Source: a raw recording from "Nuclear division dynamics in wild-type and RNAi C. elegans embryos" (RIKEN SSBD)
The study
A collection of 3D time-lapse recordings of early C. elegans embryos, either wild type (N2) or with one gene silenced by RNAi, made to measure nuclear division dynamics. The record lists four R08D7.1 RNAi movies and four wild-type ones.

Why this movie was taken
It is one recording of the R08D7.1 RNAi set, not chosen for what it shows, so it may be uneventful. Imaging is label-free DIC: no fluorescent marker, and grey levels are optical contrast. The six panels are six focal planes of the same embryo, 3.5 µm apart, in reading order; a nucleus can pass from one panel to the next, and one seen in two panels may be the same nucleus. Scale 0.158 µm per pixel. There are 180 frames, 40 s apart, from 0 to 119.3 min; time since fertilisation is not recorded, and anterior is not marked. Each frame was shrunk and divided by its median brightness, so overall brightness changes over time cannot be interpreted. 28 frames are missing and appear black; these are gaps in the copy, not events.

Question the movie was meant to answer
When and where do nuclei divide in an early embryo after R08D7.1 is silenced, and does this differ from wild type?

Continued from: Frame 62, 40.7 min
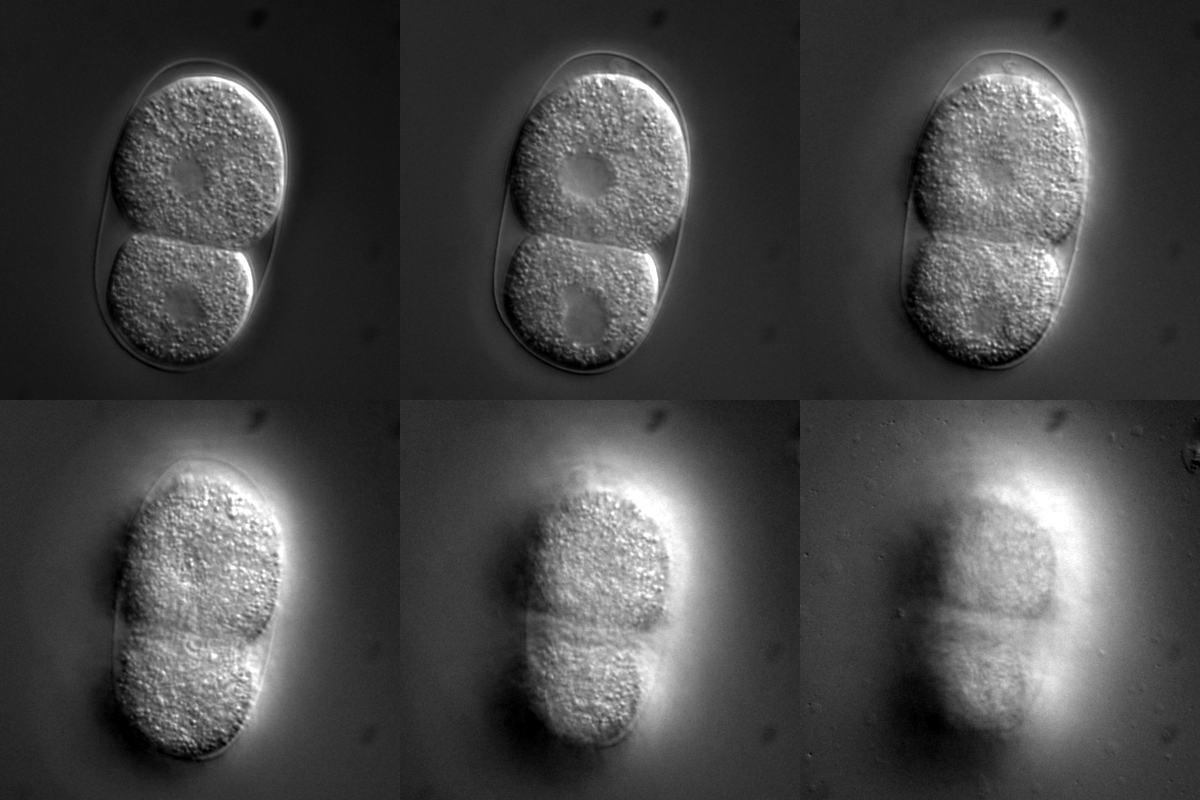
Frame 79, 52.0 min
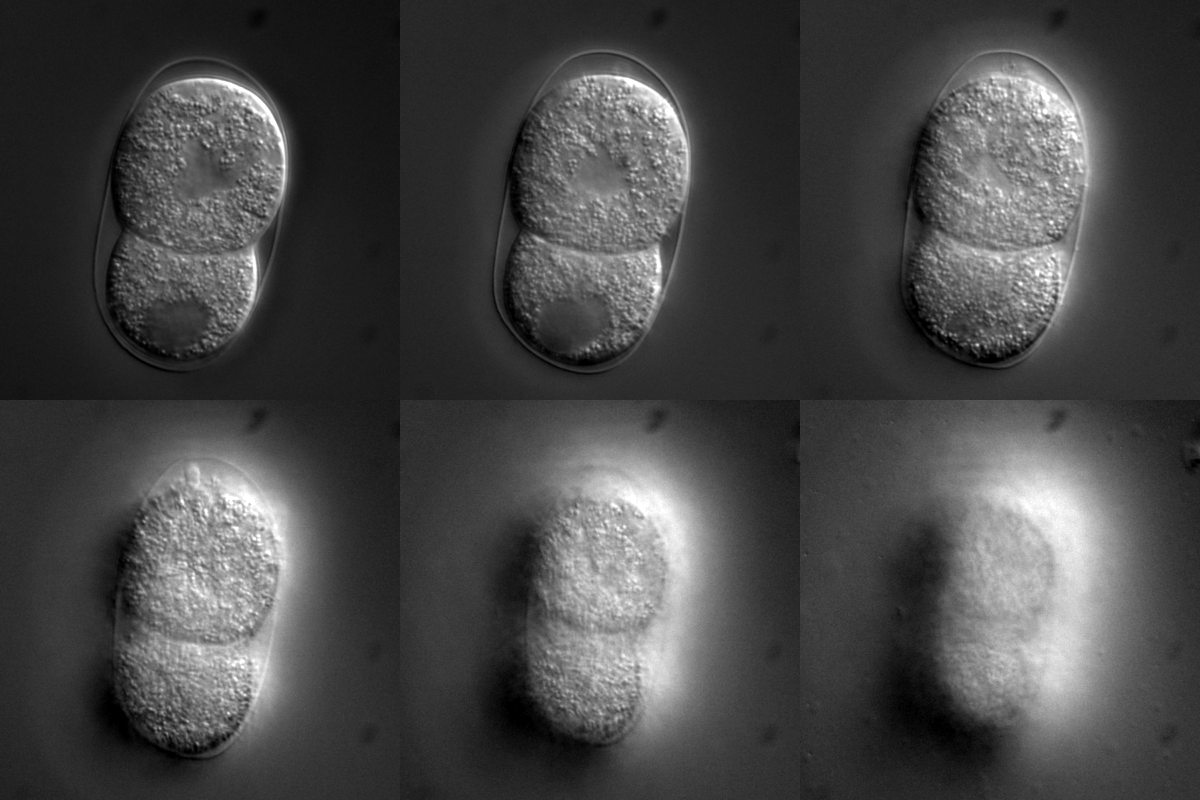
AB is entering its second mitosis before P1, the asynchrony expected in wild type. Both interphase nuclei first enlarge and stay round, consistent with nuclear import during DNA replication. AB's nucleus also crosses toward the opposite flank. It is sharply outlined at 48.0 min, but by 52.0 min its edge is irregular and smooth patches flank it at different depths. Its envelope has therefore probably broken down or is doing so. The patches may be the asters of a spindle lying across the embryo and tilted through depth, but no chromosomes are resolved.

P1 still has a large, discrete nucleus, displaced toward the posterior and one flank. In other work, P1's delay reflects unequal cell-cycle regulators, including PLK-1 and CDC-25.1, and stronger checkpoint signalling.

AB also bulges into P1, mostly by 46.7 min, probably from unequal cortical tension or pressure; the boundary's shift need not mean that AB gained volume. The division order gives no sign of an RNAi effect.

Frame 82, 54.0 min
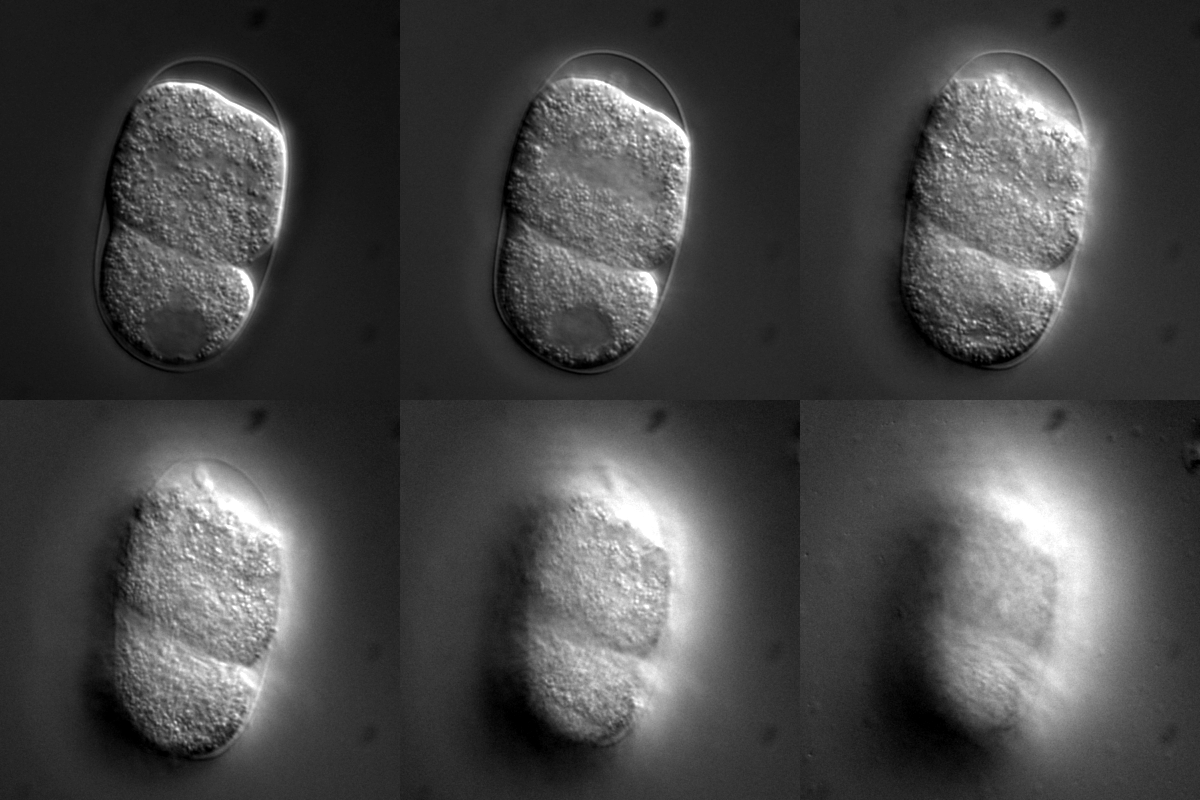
AB is probably in anaphase, while P1 still waits in prophase or late interphase. The nuclear clearing has been replaced by a long, yolk-free band running obliquely across AB in the second plane, as expected of an elongating spindle, though separated chromosomes are not resolved. This supports the earlier reading of envelope breakdown. No furrow clearly cuts AB yet.

AB has changed from round to skewed within two minutes. It presses against both sides of the shell, its anterior edge slopes and the boundary with P1 tilts the same way. In wild type, the AB spindle starts transverse and is skewed as the elongating cell meets the shell. One daughter is then pushed anteriorly (ABa) and the other posteriorly (ABp), which sets the dorsal side. Here the flank where AB advances beside P1 would probably give ABp.

P1 is deformed and pushed toward the opposite flank, but its nucleus remains discrete. Both asynchrony and skewing look normal, with no clear RNAi effect.

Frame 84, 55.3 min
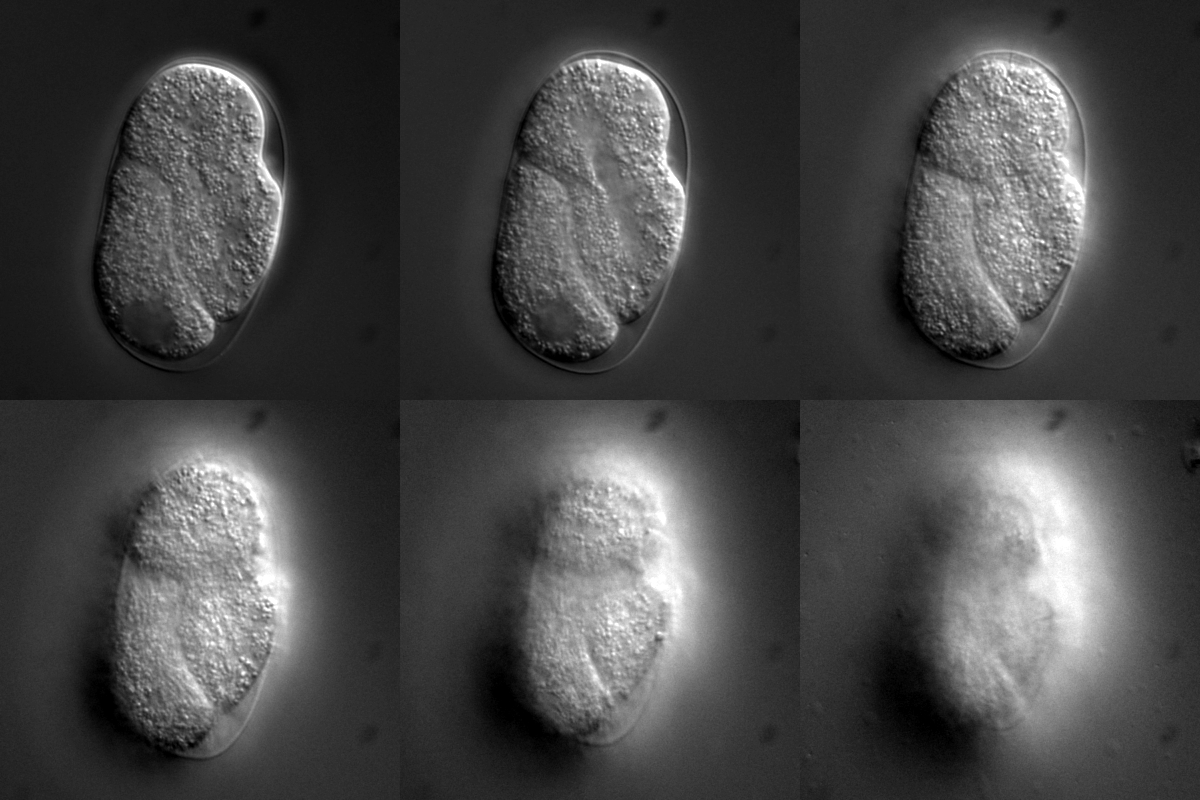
AB is in cytokinesis, and its elongating spindle has swung rapidly from an oblique, mostly transverse path to one lying closer to the embryo's long axis. In the second plane, the yolk-free spindle band now runs from the anterior half of AB into its posterior lobe. A notch on the outer flank faces a cleft advancing inward from the AB–P1 junction. The band still passes between them, so the daughters do not yet look fully separated there.

The forming ABa fills the former anterior shell gap, while ABp slides along one flank beside P1, as predicted at 54.0 min. That flank is therefore probably dorsal. Anaphase elongation inside the confining shell probably drives this skew, helped in wild type by chiral cortical flows.

P1 is squeezed into a long wedge along the opposite, probably ventral, flank. It retains a nuclear clearing near its posterior end, although the edge is softer in the second plane, so envelope breakdown may be approaching. Division order and cell arrangement still look normal.

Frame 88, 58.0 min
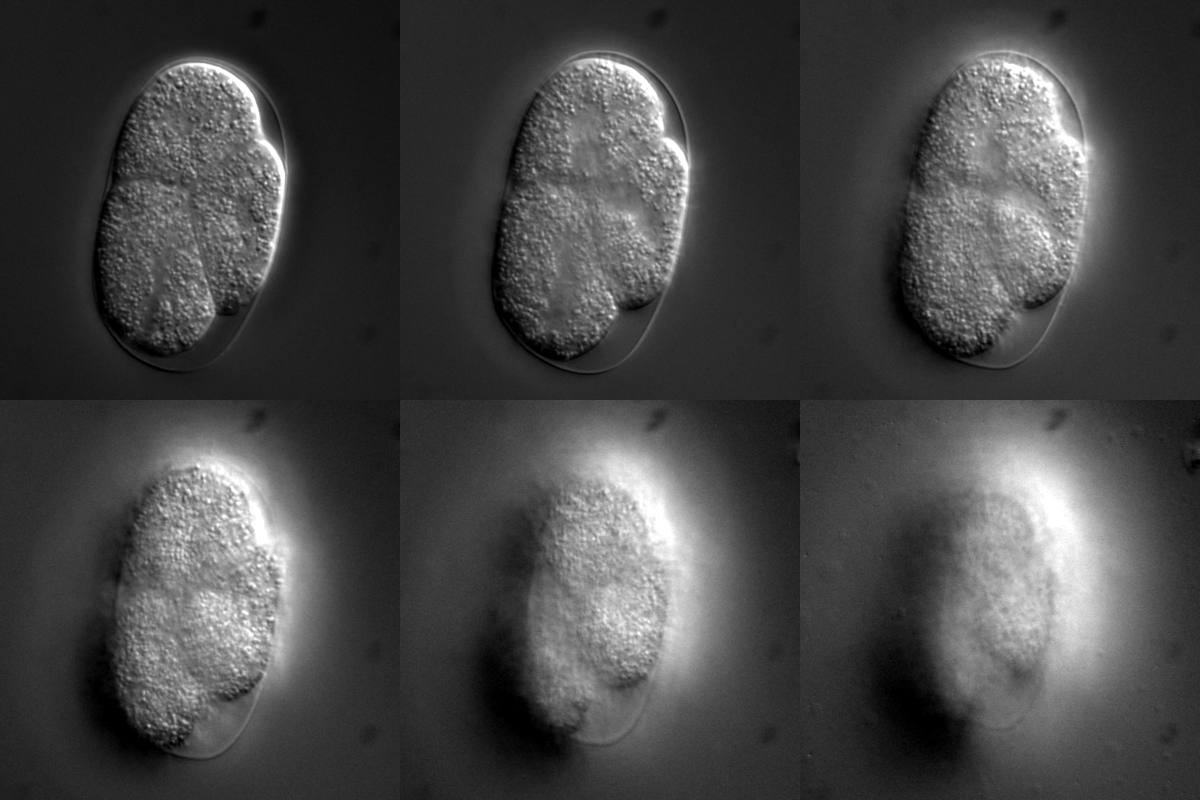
AB's daughters have largely separated, and P1 is now entering mitosis. The cleft meets the outer notch at about 56.0–56.7 min, producing a boundary that persists between ABa and ABp. By 58.0 min a clear area in ABa and a curved clear zone in ABp, both near that boundary, probably mark re-forming nuclei and nearby centrosomes. ABp has rounded up and its posterior tip has pulled back slightly, while P1 has become broader, probably because AB's elongating spindle no longer pushes against it.

P1's nucleus is still a discrete disc at 56.0 min, turns irregular at 56.7 min and loses its outline by 57.3 min, which fits envelope breakdown. The yolk-free area then lengthens anteriorly along P1's long axis, as expected of a spindle forming on the axis needed for another asymmetric division. No chromosomes or P1 furrow are visible.

P1 follows AB in the normal order, but its envelope breaks down roughly 5–8 min after AB's, allowing for missing frames. That lag is long: it is about 2.5 min in a wild-type embryo of this study, and P1 usually divides some 2 min after AB (PMC7859328). A generally slower cell cycle would account for part of it.

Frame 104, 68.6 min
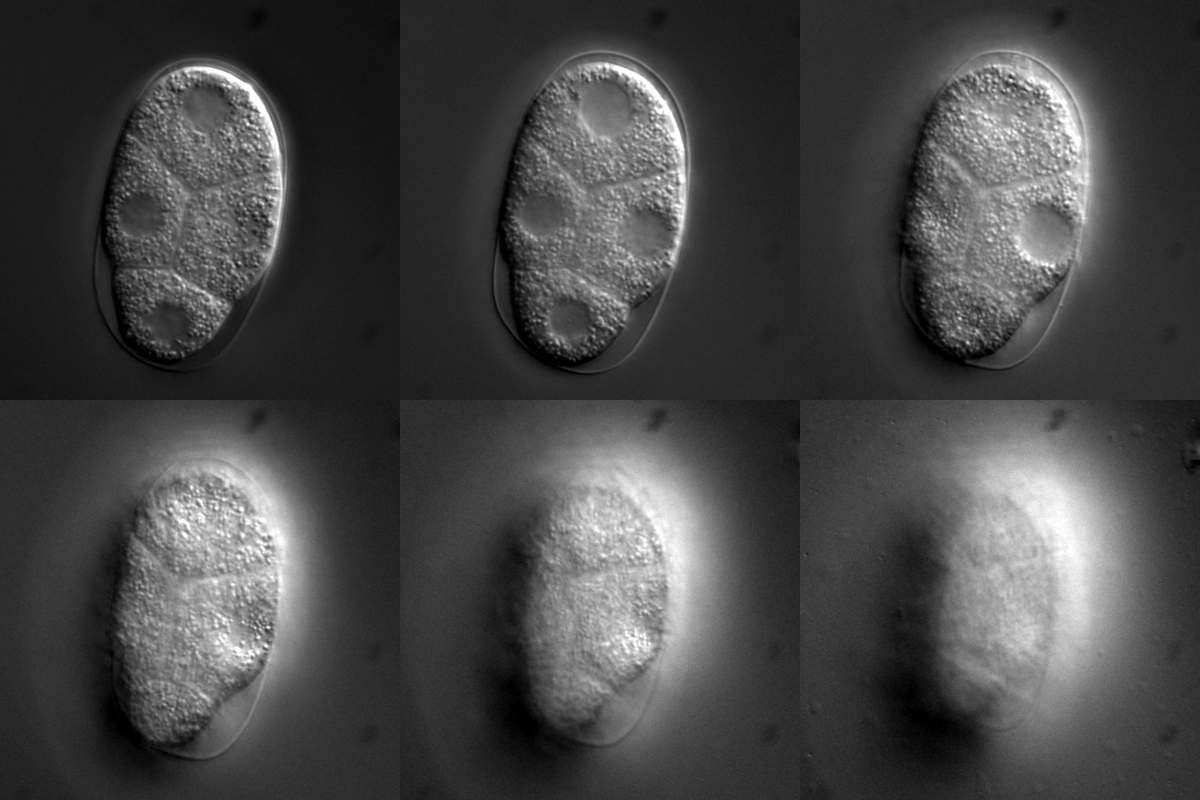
P1 has divided unequally, completing the four-cell embryo, and all four cells are now in interphase. By 60.0 min a boundary cuts off a small posterior P2 from the larger EMS, as expected when the posteriorly placed spindle positions the furrow. This boundary comes roughly 3–4 min after AB's, so the order holds through cytokinesis. EMS fills the flank opposite ABp, strengthening the ventral and dorsal assignments.

The nuclei re-form in the same order: the AB daughters' are visible by 60.0–61.3 min, EMS's emerges at about 61.3 min and P2's is distinct by 63.3 min. All four then enlarge and round up, consistent with nuclear import. ABa's nucleus moves anteriorly, away from the division site.

P2 changes from a flattened oval to a taller wedge, and the cleft beside ABp largely closes as they adhere more closely. In wild type, such contacts let P2 signal through Notch to ABp and through Wnt to EMS, but fate is not visible here. No RNAi effect is evident.

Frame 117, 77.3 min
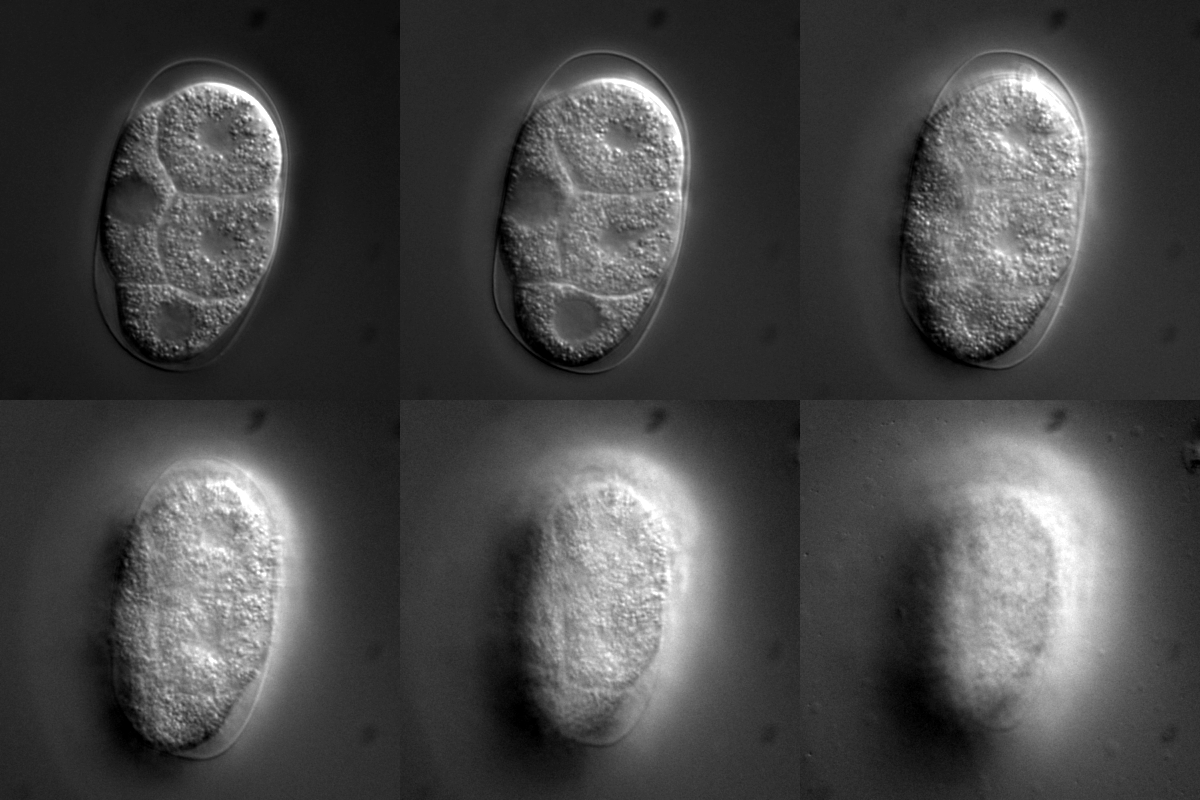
ABa and ABp are entering mitosis together, ahead of EMS and P2, continuing the normal order. Both AB-daughter nuclei are still discrete at 73.3 min and softer at 74.6 min. By 76.7–77.3 min they are replaced by smaller, irregular granule-poor patches, so their envelopes have probably broken down. Similar patches recur through several focal planes, suggesting spindles lying largely through depth. In wild type, these cells divide roughly left–right, which would be the depth axis here if the dorsal–ventral assignment is right. No furrow or resolved chromosomes confirm this yet.

EMS and P2 keep large, distinct nuclei, although the EMS nucleus has shifted slightly anteriorly, close to the outer flank.

The cells also rearrange: ABa rounds and withdraws from the anterior shell as EMS extends along its flank, and the ABp–P2 contact broadens as their outer cleft closes. Mitotic cortical tension and adhesion probably drive this.

The pace is slow: about 25 min separate AB's envelope breakdown from its daughters', against 14–16 min in two wild-type embryos of this study and roughly 15–17 min in three other R08D7.1 embryos. The delay is thus not shared by the RNAi set.

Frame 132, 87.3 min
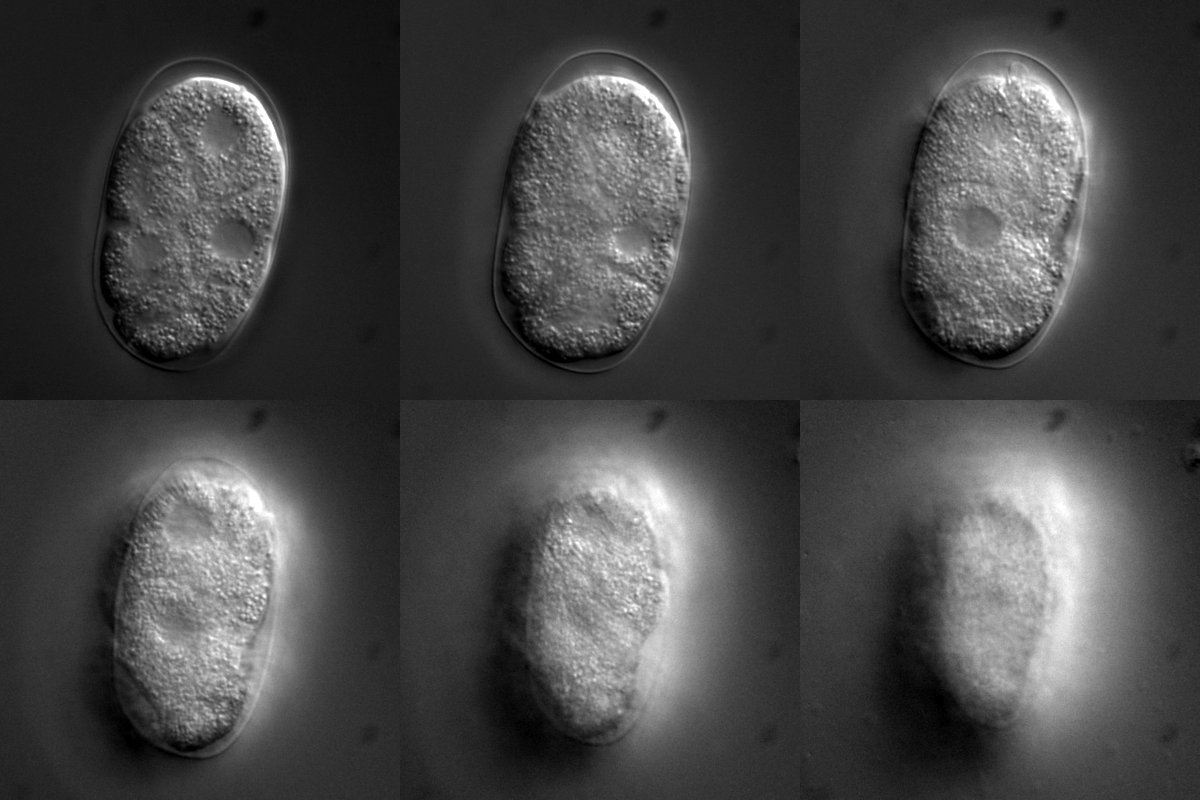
The embryo is moving through its third round of division in the normal order: the AB daughters, then EMS, then P2. Round nuclei have re-formed in AB descendants by 82.6 min, and ABa and ABp each now have one in the first planes and a second in the third and fourth. This supports the predicted left–right spindles and makes four AB cells, though few of the new boundaries are resolved. The deeper ABp-derived nucleus becomes round and moves toward mid-embryo, probably through centrosome-driven centring.

EMS keeps a discrete nucleus at 80.0 min but its outline is lost by 82.6–83.3 min. A notch forms on its ventral flank by 86.0 min, with a clear area on each side at 87.3 min, so EMS is probably in cytokinesis or has just divided into anterior MS and posterior E.

P2 retains its nucleus at 82.6 min; its outline softens from 84.0 min and is gone by 87.3 min, fitting envelope breakdown. No P2 furrow is evident. The order gives no sign of an RNAi effect.

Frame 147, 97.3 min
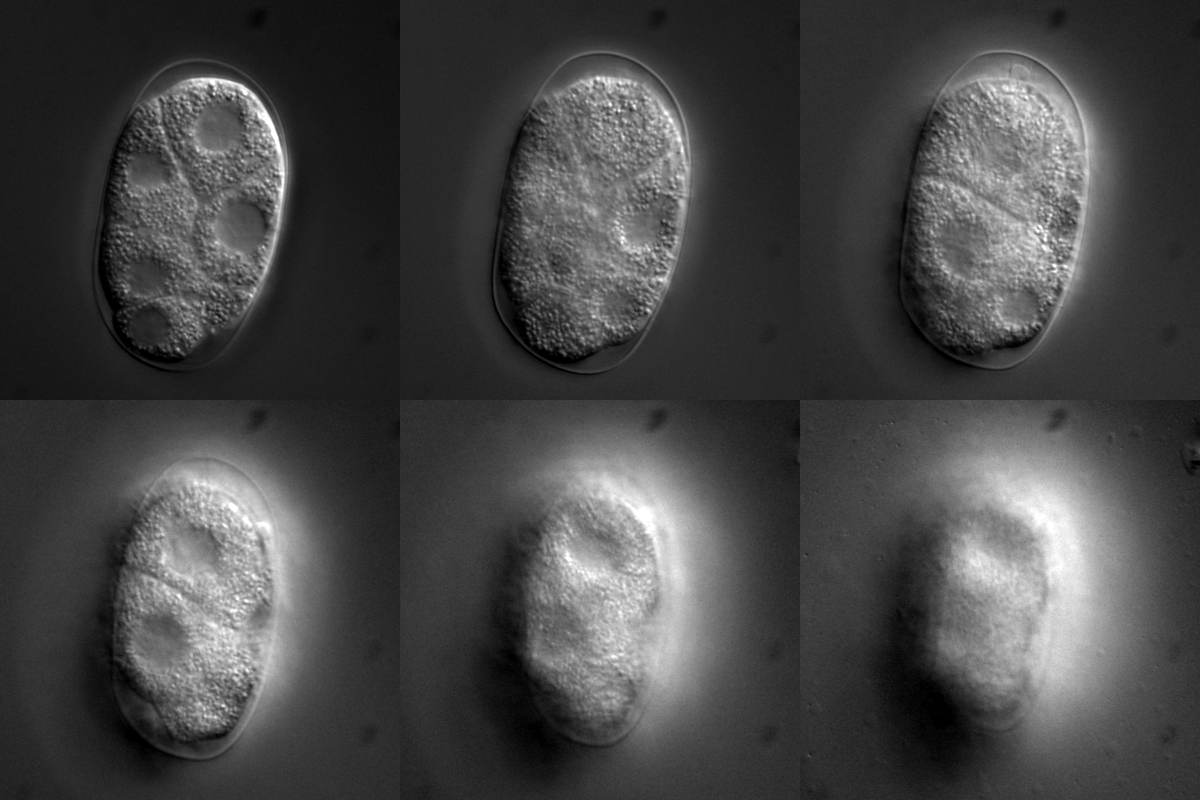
P2 has now divided, which completes the eight-cell embryo. A furrow cuts in at its posterior end by 88.0 min, about two minutes after EMS's, and does not regress. A nucleus is distinct on the ventral side by 91.3 min, next to E, and its sister lies toward the dorsal side and deeper. By position these are probably P3 and C respectively, the arrangement expected in wild type, where P2's polarity places the germline daughter beside E.

E's nucleus emerges from a faint clearing by 88.7 min and MS's by about 92–93 min, confirming that the EMS furrow completed. Four AB, MS, E, C and P3 nuclei can now be counted across the planes.

The AB-derived nuclei enlarge, as expected from continuing import in interphase, and the deeper ABp-derived nucleus shifts further in depth. The boundary between the deeper ABa and ABp descendants sharpens, probably as the cells press together. No AB-derived nucleus has clearly broken down, so the next round has not visibly begun, and no RNAi effect is evident.

